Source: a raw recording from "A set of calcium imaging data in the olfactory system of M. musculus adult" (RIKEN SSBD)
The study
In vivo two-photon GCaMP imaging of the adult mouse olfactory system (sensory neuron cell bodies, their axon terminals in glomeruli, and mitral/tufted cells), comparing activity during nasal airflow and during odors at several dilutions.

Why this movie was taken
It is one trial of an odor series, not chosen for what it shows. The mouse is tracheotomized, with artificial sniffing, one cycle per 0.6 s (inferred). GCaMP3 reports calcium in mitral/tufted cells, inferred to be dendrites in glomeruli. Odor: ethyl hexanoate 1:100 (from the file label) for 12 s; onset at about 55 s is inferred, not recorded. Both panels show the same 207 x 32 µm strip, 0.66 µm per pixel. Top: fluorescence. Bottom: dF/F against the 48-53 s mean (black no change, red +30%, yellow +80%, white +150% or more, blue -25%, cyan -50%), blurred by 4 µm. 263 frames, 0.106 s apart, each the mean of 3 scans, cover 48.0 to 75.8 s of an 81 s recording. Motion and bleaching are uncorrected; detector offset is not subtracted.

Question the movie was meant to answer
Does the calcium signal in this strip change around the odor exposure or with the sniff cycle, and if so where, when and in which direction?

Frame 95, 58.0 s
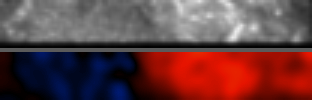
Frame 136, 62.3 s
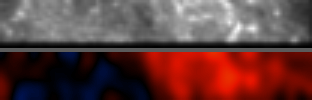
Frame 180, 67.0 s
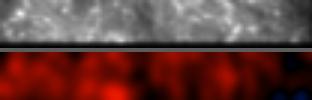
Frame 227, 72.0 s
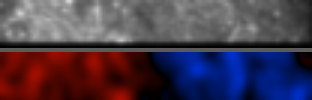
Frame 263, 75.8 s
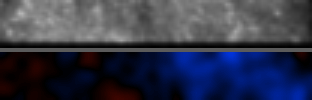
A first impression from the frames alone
A glomerulus-sized territory that odor does not excite responds at odor offset. Seen: this territory sat 2-8% below rest early in the odor, reached about 36% above rest at 67.5 s as its neighbour's sniff pulses ended, and decayed over about 8 s, stopping sharply at the gap. The summary records the same sequence in three other trials. Known: offset-excited bulb neurons and glomeruli exist but are rare. Inference: ongoing airflow-driven input is held down by ethyl hexanoate and rebounds, either in the sensory axons or because lateral inhibition lifts. A fall through an inhibitory high concentration into an excitatory low one is a third possibility, because 1:100 is strong and odor clears gradually.

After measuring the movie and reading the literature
Patch beside an odor-activated glomerulus rebounds after odor
While one patch of a mouse's smell centre fires with every sniff of a fruity odor, the patch beside it loses more than half of its own small sniff rhythm, then brightens by 35-44% within roughly one sniff of the odor's apparent end in 4 of 4 trials of one strip, and takes several seconds to settle.

The tests that would settle the cause could not be run: no blank-air, dilution, duration, axon-terminal or odor-trace data are available. What follows counts 4 of 4 trials of one strip.

The strip holds two territories of mitral/tufted neuropil separated by a dim gap. The right one answers ethyl hexanoate with a pulse on every artificial sniff. The left one, as the first reader said, responds when the odor ends. In the main trial it sits 3-4% below rest early in odor, peaks at +35% at 67.50 s and decays with a time constant of 4.3 s. The other trials peak at +37 to +44%. The half-rise comes 0.53-0.64 s after the right side's last odor pulse, about one sniff, and the signal stops at the gap.

Two corrections. The early dip is small, only 1-2% in two trials. And the territory ramps to 6-8% above rest before offset in all four.

A tissue drift of up to 1.3 µm builds during odor. It does not jump at offset, and registering the frames changes nothing material, so it cannot make the step. The ramp, however, follows a similar time course, and an axial focus shift could contribute to it. Averaging, blur and baseline choice cannot produce opposite changes on either side of a fixed border.

I then measured the sniff rhythm. At rest the left territory has a small, clear one. Early in odor it drops to 12-40% of that in 4 of 4 trials while the right side's grows; after odor it returns 1.2-1.9 times larger, at a phase within 34 degrees. It reaches noise only in trial 22; the residue in the other three may be bleed from the right. So the left territory had ongoing sniff-locked activity and odor reduced it. That much is seen. That it is airflow drive, and that the overshoot is a rebound from its suppression, is inferred (about 0.75). The ramp without recovery of the rhythm argues against simple block and release. A concentration window (about 0.18) is disfavoured by the absence of an onset transient but survives. Sensory inhibition, bulbar inhibition and feedback cannot be separated.

The phenomenon is known. PMC13066794 reports in mouse mitral/tufted glomeruli that suppressed glomeruli activate after odor while ON glomeruli are suppressed. PMC3578271 reports OFF and inhibited glomerular regions and rebound firing. The probable source paper could not be read. What remains as new is the reduction and return of the sniff rhythm in the same territory, in one animal at one dilution.

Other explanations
(1) Concentration window (L excited only by weak residual odor after a blocking dose): about 0.18. For: strong dose; the late ramp accompanies a declining R; PMC3578271 saw 8 of 492 ON cells become INHIBITED at high dose. Against: no onset transient in 4 of 4 (onset may be too fast); R at or below rest while L stays up (R may be less sensitive); in trial 24 R partly recovers at 63-65 s while L keeps ramping. Not excluded without dilutions.

(2) Valve or flow-switch response at offset: about 0.05. Against: no response at onset, slow decay. No blank trial, so not excluded.

(3) Motion or focus as cause of the offset step: below 0.02. The step occurs with no change in drift; registration leaves it unaltered; L and R move oppositely across a fixed border; similar drift (about 0.9 px) goes with L at -1 to -2% in odor and +12 to +15% afterwards in trial 22. As contributor to the small late-odor ramp or slow tail: possible, since axial shift cannot be measured.

(4) Bleaching, normalisation or display: below 0.01; the gray panel shows the same step.

(5) Site of suppression: not separable. PMC8059884 found suppressed M/T calcium nearly always with reduced glutamate input (favours input side); PMC13066794 argues sensory inhibition is unlikely to be the sole cause.

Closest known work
NEAREST, PMC13066794 (opened): two-photon calcium imaging of mouse M/T dendrites in glomeruli; ON and OFF ensembles nearly mutually exclusive and anticorrelated; glomeruli suppressed in odor activate afterwards, ON glomeruli are suppressed after odor; seconds to a minute. Same phenomenon. Differs: 5-s odors, other odors, GCaMP6f, no artificial sniffing; no sniff-locked analysis in the passages read. LEFT AS NEW: only the reduction and return of the sniff rhythm in the same territory, in one field.

PMC3578271 (opened): of 91 responding glomerular regions 87% ON, 11% INHIBITED, 2% OFF; rebound firing in 4 of 7 inhibited neurons. Mostly juxtaglomerular cells.

PMC8059884 (opened): suppressed M/T calcium accompanies suppressed glutamate input; no offset rebound found in the passages read.

PMC6397952 (opened): M/T cells respond to concentration decrements; spikes.

PMC13116878 (opened): airflow-dependent basal glomerular activity, which lets odors act by decreases.

PMC11908152 (opened): suppressed and non-monotonic M/T glomeruli; no match for 'offset' or 'rebound' in the second text search.

PMC7335155 (opened): sensory-neuron antagonism; mentions inhibitory responses.

Patterson et al. 2013 PNAS (odor afterimage): seen only as a citation, not opened.

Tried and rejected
Motion: registration of every frame leaves L's mean and rhythm nearly unchanged, and sniff-frequency motion is not larger before odor (0.02-0.06 px) than in odor (0.02-0.12 px), so motion does not explain the resting rhythm. Bleed of R into L: at most 2-8% of R's rhythm, too little for the pre or post rhythm, possibly enough for the residue in odor. Averaging 3 scans (0.106 s) gives over five samples per sniff and damps the rhythm equally in all windows; the 4 µm blur can smear only the border; the 48-53 s baseline sets zero but cannot create a step; the excerpt ends before full recovery. Complete abolition of the rhythm: rejected for 3 of 4 trials. Onset transient as sign of a concentration window: none in 4 trials. Rhythm in the first 2 s after offset: poorly determined (r2 0.22-0.39), so not claimed.

